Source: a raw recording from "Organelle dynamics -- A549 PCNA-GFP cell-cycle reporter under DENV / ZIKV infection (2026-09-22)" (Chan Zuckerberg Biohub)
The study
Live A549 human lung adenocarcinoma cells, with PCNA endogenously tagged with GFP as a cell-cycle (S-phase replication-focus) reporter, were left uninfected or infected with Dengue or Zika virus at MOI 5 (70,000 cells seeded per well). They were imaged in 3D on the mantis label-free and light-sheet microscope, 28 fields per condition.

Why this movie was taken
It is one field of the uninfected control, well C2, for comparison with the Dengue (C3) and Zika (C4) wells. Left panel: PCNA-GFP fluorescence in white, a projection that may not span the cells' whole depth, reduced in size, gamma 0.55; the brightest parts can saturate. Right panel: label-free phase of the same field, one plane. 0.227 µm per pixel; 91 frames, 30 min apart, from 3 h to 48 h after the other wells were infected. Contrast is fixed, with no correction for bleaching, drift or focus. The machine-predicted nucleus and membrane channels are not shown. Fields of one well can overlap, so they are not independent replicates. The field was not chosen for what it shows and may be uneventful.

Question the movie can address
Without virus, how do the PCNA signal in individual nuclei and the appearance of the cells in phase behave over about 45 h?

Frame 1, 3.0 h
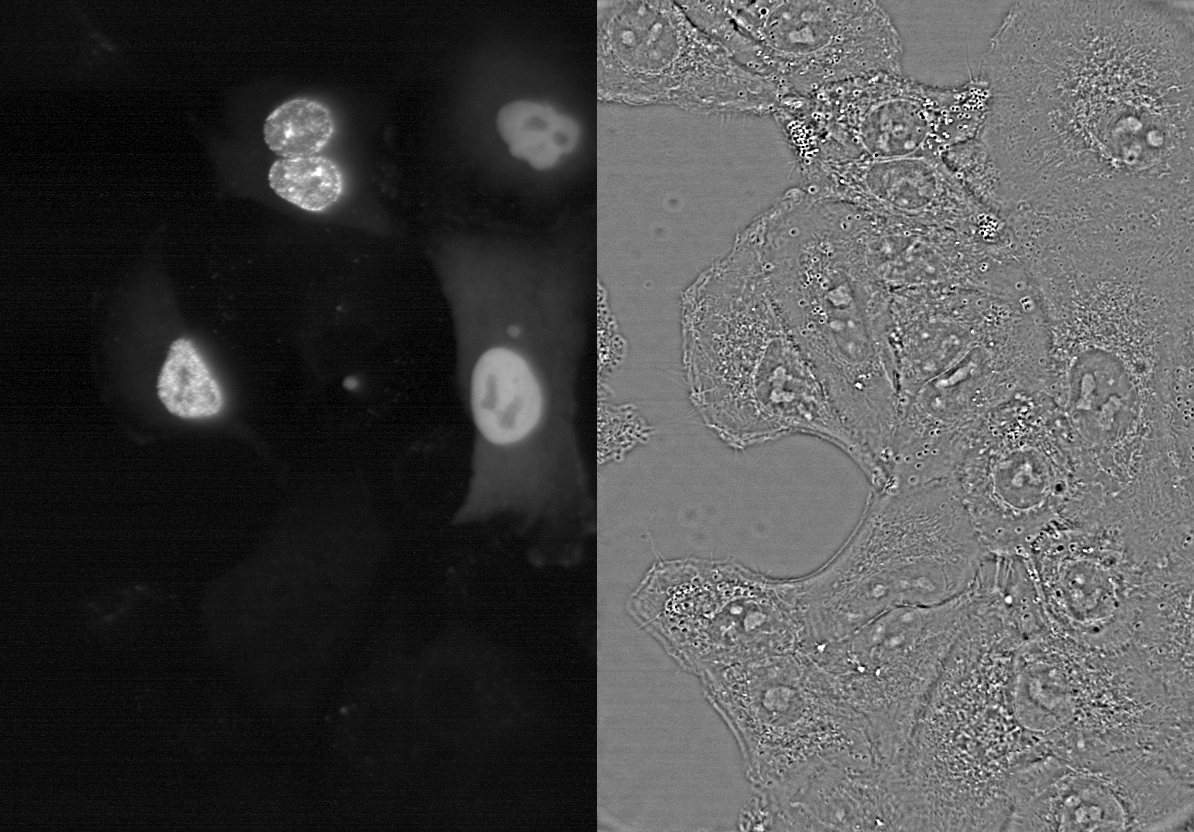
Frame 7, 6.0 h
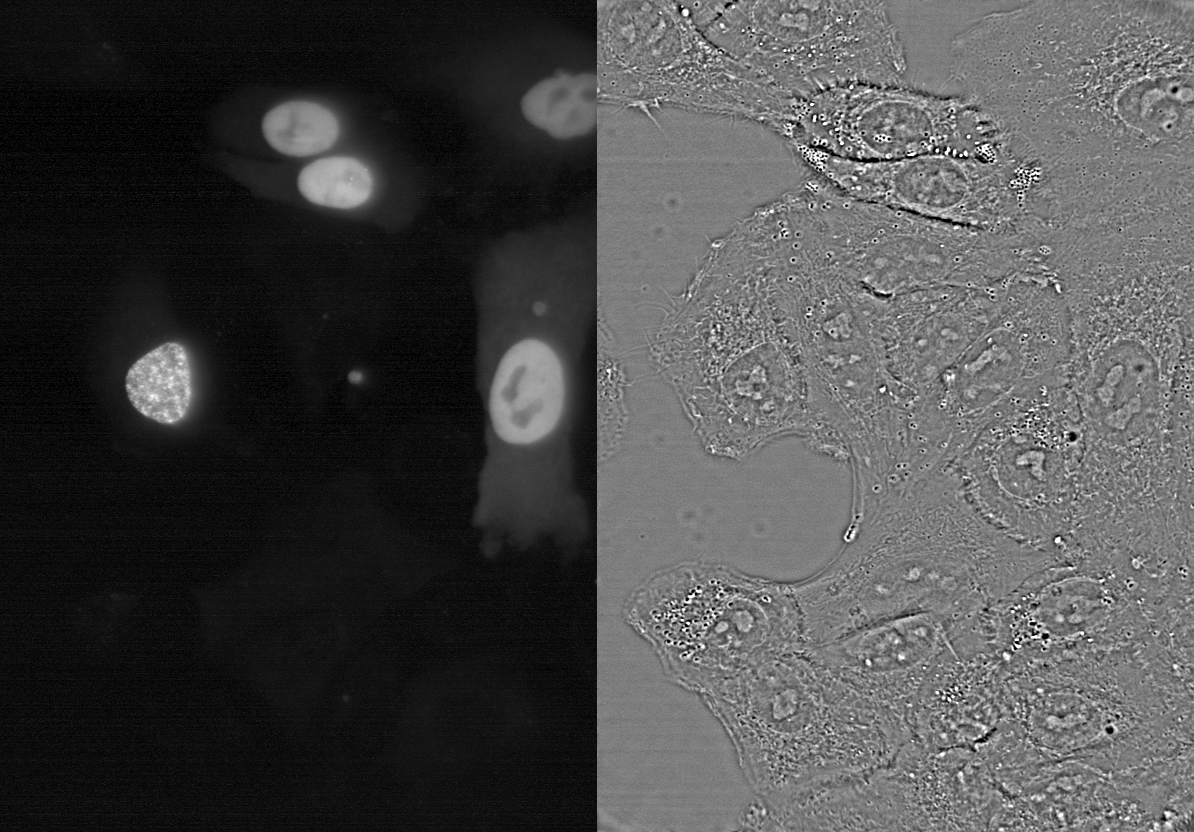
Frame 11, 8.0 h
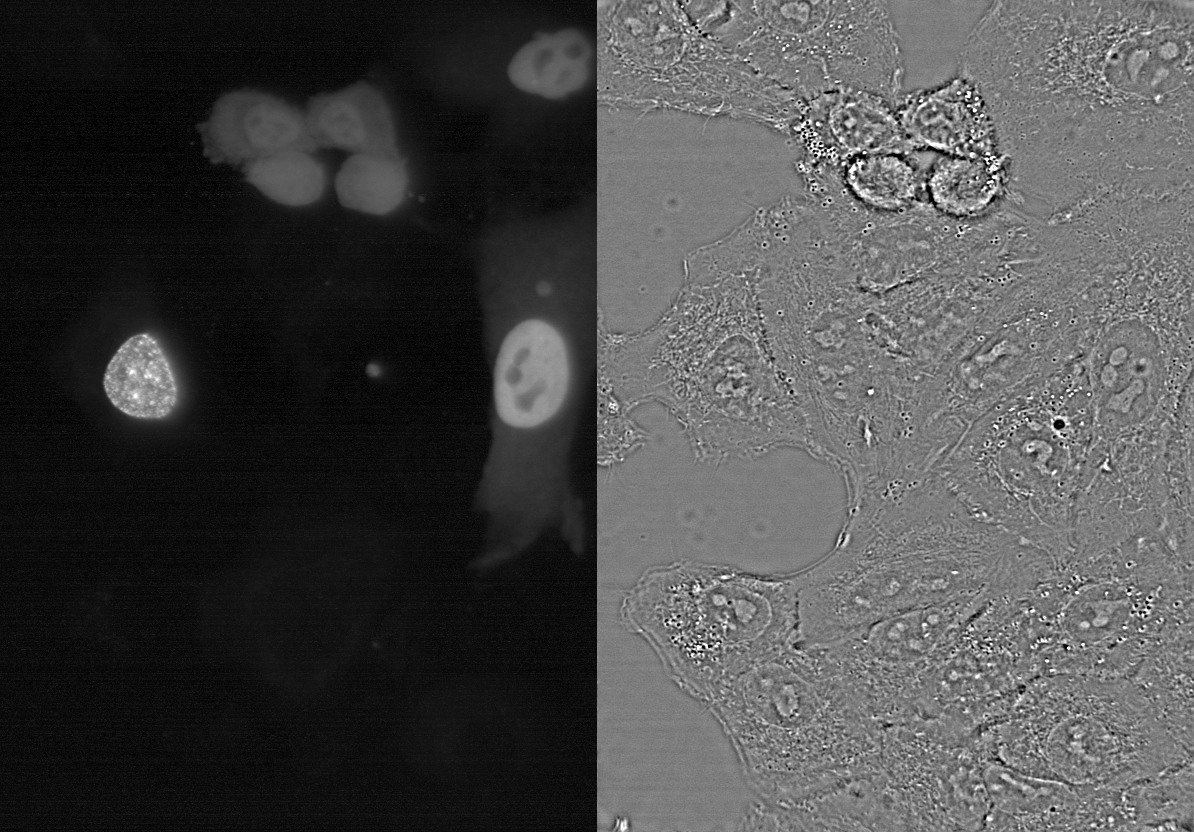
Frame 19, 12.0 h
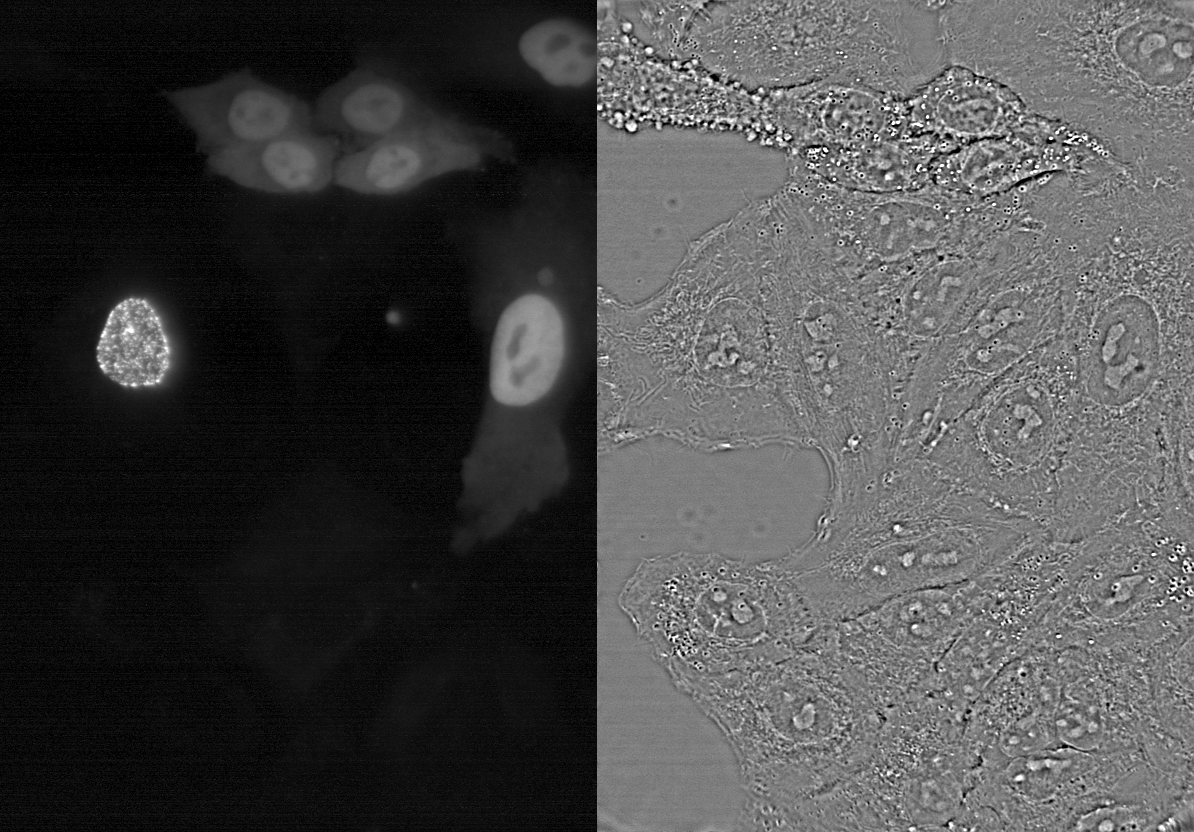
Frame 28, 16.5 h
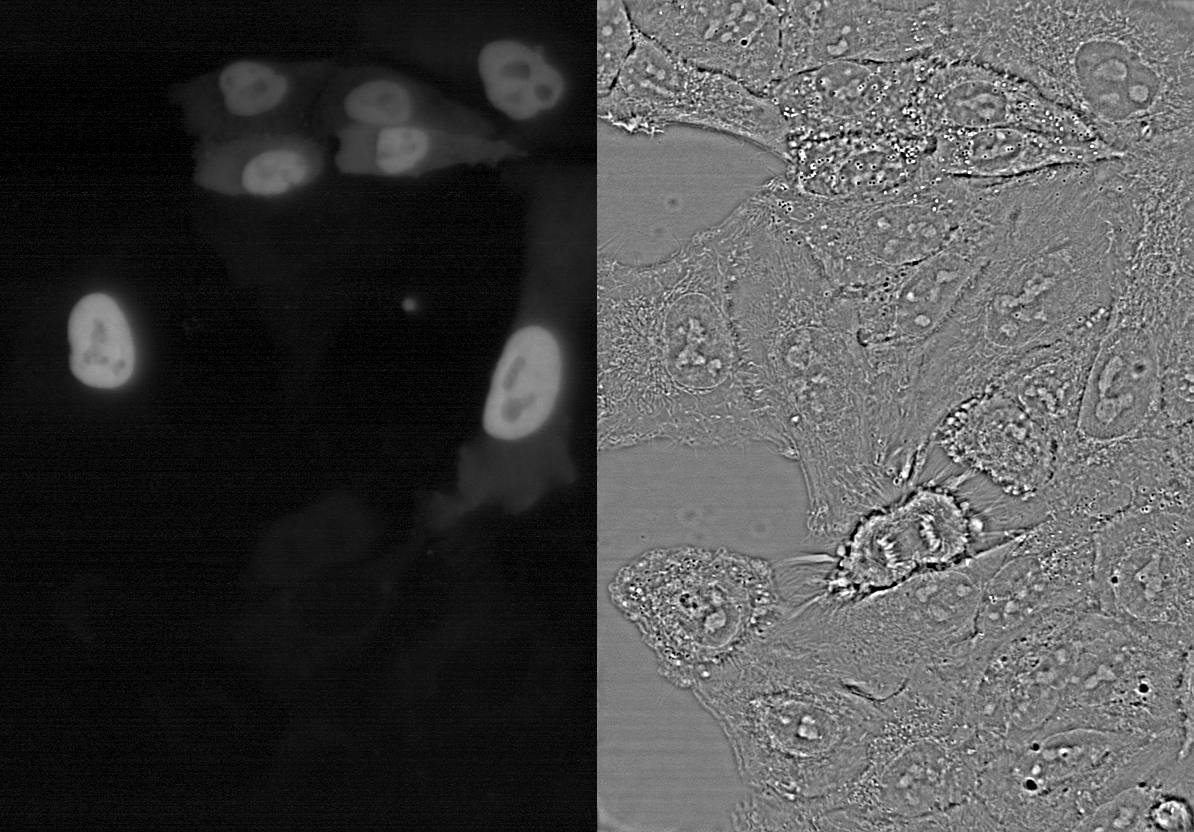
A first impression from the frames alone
Cytoplasmic PCNA may separate G1 from G2 among smooth nuclei, and points to G1 for the large cell. Seen: new daughters keep clear cytoplasmic PCNA through G1. In the first older daughter it is visible at S entry near 21 h and faint by 26 h, while the late-starting fourth daughter still shows it at 31 h. Smooth nuclei shown by later division to be in G2 (15.5 to 17.0 h, 42.5 to 44.0 h) have much darker cytoplasm. The large smooth cell has an obvious cytoplasmic signal from 3.0 h, like the G1 daughters. Known: mitosis releases PCNA to the cytoplasm and nuclei reimport it. Inference: the nuclear share keeps rising through G1 and into S, so the ratio could stage cells that the notes could not. This favours a G1-like or quiescent state over G2 arrest for the large cell. Expression level, cell thickness and the gamma display could mislead.

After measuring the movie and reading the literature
PCNA thins in the cytoplasm during DNA copying
In 21 of 23 tracked lung cancer cells the replication protein PCNA became scarcer in the cytoplasm, typically by about half, within hours of the start of DNA copying, and its nucleus-to-cytoplasm ratio helps tell smooth nuclei before copying from those after it, although the two groups overlap.

Tests that could not be run come first: no DNA content, geminin, thickness marker or linear 3D data exist here, and all uninfected fields are one well. The cause is untested.

A smooth PCNA nucleus may precede or follow S phase. The first reader proposed that cytoplasmic PCNA separates the two and pointed to G1 for one large cell.

As an average cue this holds. In five control fields, staged by foci alone, median N/C is 5.8 in 28 late-G1 tracks and 17.9 in 39 G2 tracks (AUC 0.89), and 9 of 10 tracks with both phases are higher in G2. But a cut at 8 misplaces 8 of 28 and 3 of 39, and the main movie is weakest (0.77). Nor is the cytoplasm the whole reason: in those 10 pairs nuclear signal rises in all, cytoplasm is lower in 7.

The clearest event is at S entry. Cytoplasm falls in 21 of 23 tracks between the last hours of G1 and 4-7 h after foci appear, by at least a quarter in 17, median 0.54. At a pseudo-onset 7.5 h earlier it falls in 9 of 22. In a fixed set of 17 tracks it is flat for 8 h, then declines bin by bin to 0.51. The far ring (19 of 23), isolated cells (8 of 9) and cells that barely move vertically (14 of 15) agree. Two tracks rise instead. This revises the proposed steady climb through G1, although the left pair does lose cytoplasm in early G1, when cells also flatten.

The low level does not reliably persist: at S end cytoplasm rises more than 1.25-fold in 15 of 39 events and falls below 0.8 in 6. Capture by replication sites may therefore contribute. In the Dengue field only 2 of 3 onsets show the fall.

The large cell answers its own question. Followed continuously, it forms foci at 35.0 h, so it was before S, not permanently quiescent or held in G2. Its early N/C of 7.4 fits; just before S its 30-45 lies inside the G2 range, so a late snapshot would mislead. Tetraploid G1 or endoreplication stays open.

Could processing produce this? The projection may omit depth and the black point clips faint cytoplasm, exaggerating high ratios; thinning remains possible (about 0.25). Blur works against the fall. Averaging is not the source, since individual tracks show it.

The nearest paper opened, PMC5464964, reports nuclear PCNA rising at S entry; that half is known. The cytoplasmic fall was not in the passages read or elsewhere in a limited search.

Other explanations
1. Cell spreading or thickness lowers projected cytoplasm. Likely explains part of the left pair's early-G1 fall. Against it as sole cause at S: flat for 8 h before foci in 17 tracks, and 9 of 22 falls at a pseudo-onset. Not excluded, since no thickness marker; 0.25.
2. Capture by replication foci. Supported by timing and by the cytoplasmic rise in 15 of 39 S-end events; against as sole cause: G2 cytoplasm is still below G1 in 7 of 10. About 0.3 as a major contributor (it is a form of the best explanation).
3. Nuclear synthesis alone. Fits nuclear gain in 10 of 10 G2 pairs and explains much of the ratio; does not predict cytoplasmic loss. About 0.15 as sole driver.
4. Blur from bright nuclei. Real, but adds signal to the ring as nuclei brighten, against the fall. Under 0.05.
5. Bleaching, illumination or field position. 14 of 15 tracks with little vertical movement still fall; time-matched neighbours do not (10 of 11). Under 0.05.
6. Mask bias. Explains part of the first-hour nuclear jump, not the fall in near and far rings.
7. Large cell: G2 then endoreplication (about 0.15) or tetraploid G1 after failed mitosis. Its large nucleus (about 6,300 px against about 2,300) permits both; undecidable here.

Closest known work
PMC5464964 (passages opened) is nearest: endogenous mRuby-PCNA as all-in-one cell-cycle reporter. Same: smooth G1 and G2 nuclei, foci in S, release to cytoplasm at mitosis, nuclear PCNA low for 8-10 h then rising about 2-fold, with the rise marking S entry. So the nuclear half of our ratio is known. Different: it uses nuclear intensity and granularity; the passages read give cytoplasmic cyclins but no cytoplasmic PCNA fall, N/C ratio or G1/G2 call from it. That cytoplasmic part is what is left as new.
PMC4448323 (passages opened): fixed-cell PCNA patterns; says PCNA is evenly spread over the nucleus in both G1 and G2; the word search returned no cytoplasmic PCNA.
PMC2882901 (passages opened): chromatin-bound PCNA and Mcm6 after extraction, a different quantity.
PMC4741580, PMC7349641, PMC3617190: search abstracts only, not opened.

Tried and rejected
- 'Cytoplasm stays low through G2', in my first draft: narrowed after checks (7 of 10 lower; 15 of 39 rise at S end).
- Steady rise of the ratio through G1: not seen in the pooled last 6-8 h, though the main movie's left pair does show it in early G1.
- Nuclear area as staging cue: AUC 0.58.
- Absolute nuclear brightness: AUC 0.85 but position-dependent.
- First tracker timed out, rerun as a check. Hand-seeded masks were noisy for touching nuclei and newborn cells; used for the large cell and examples only.
- Dengue field: too few events.

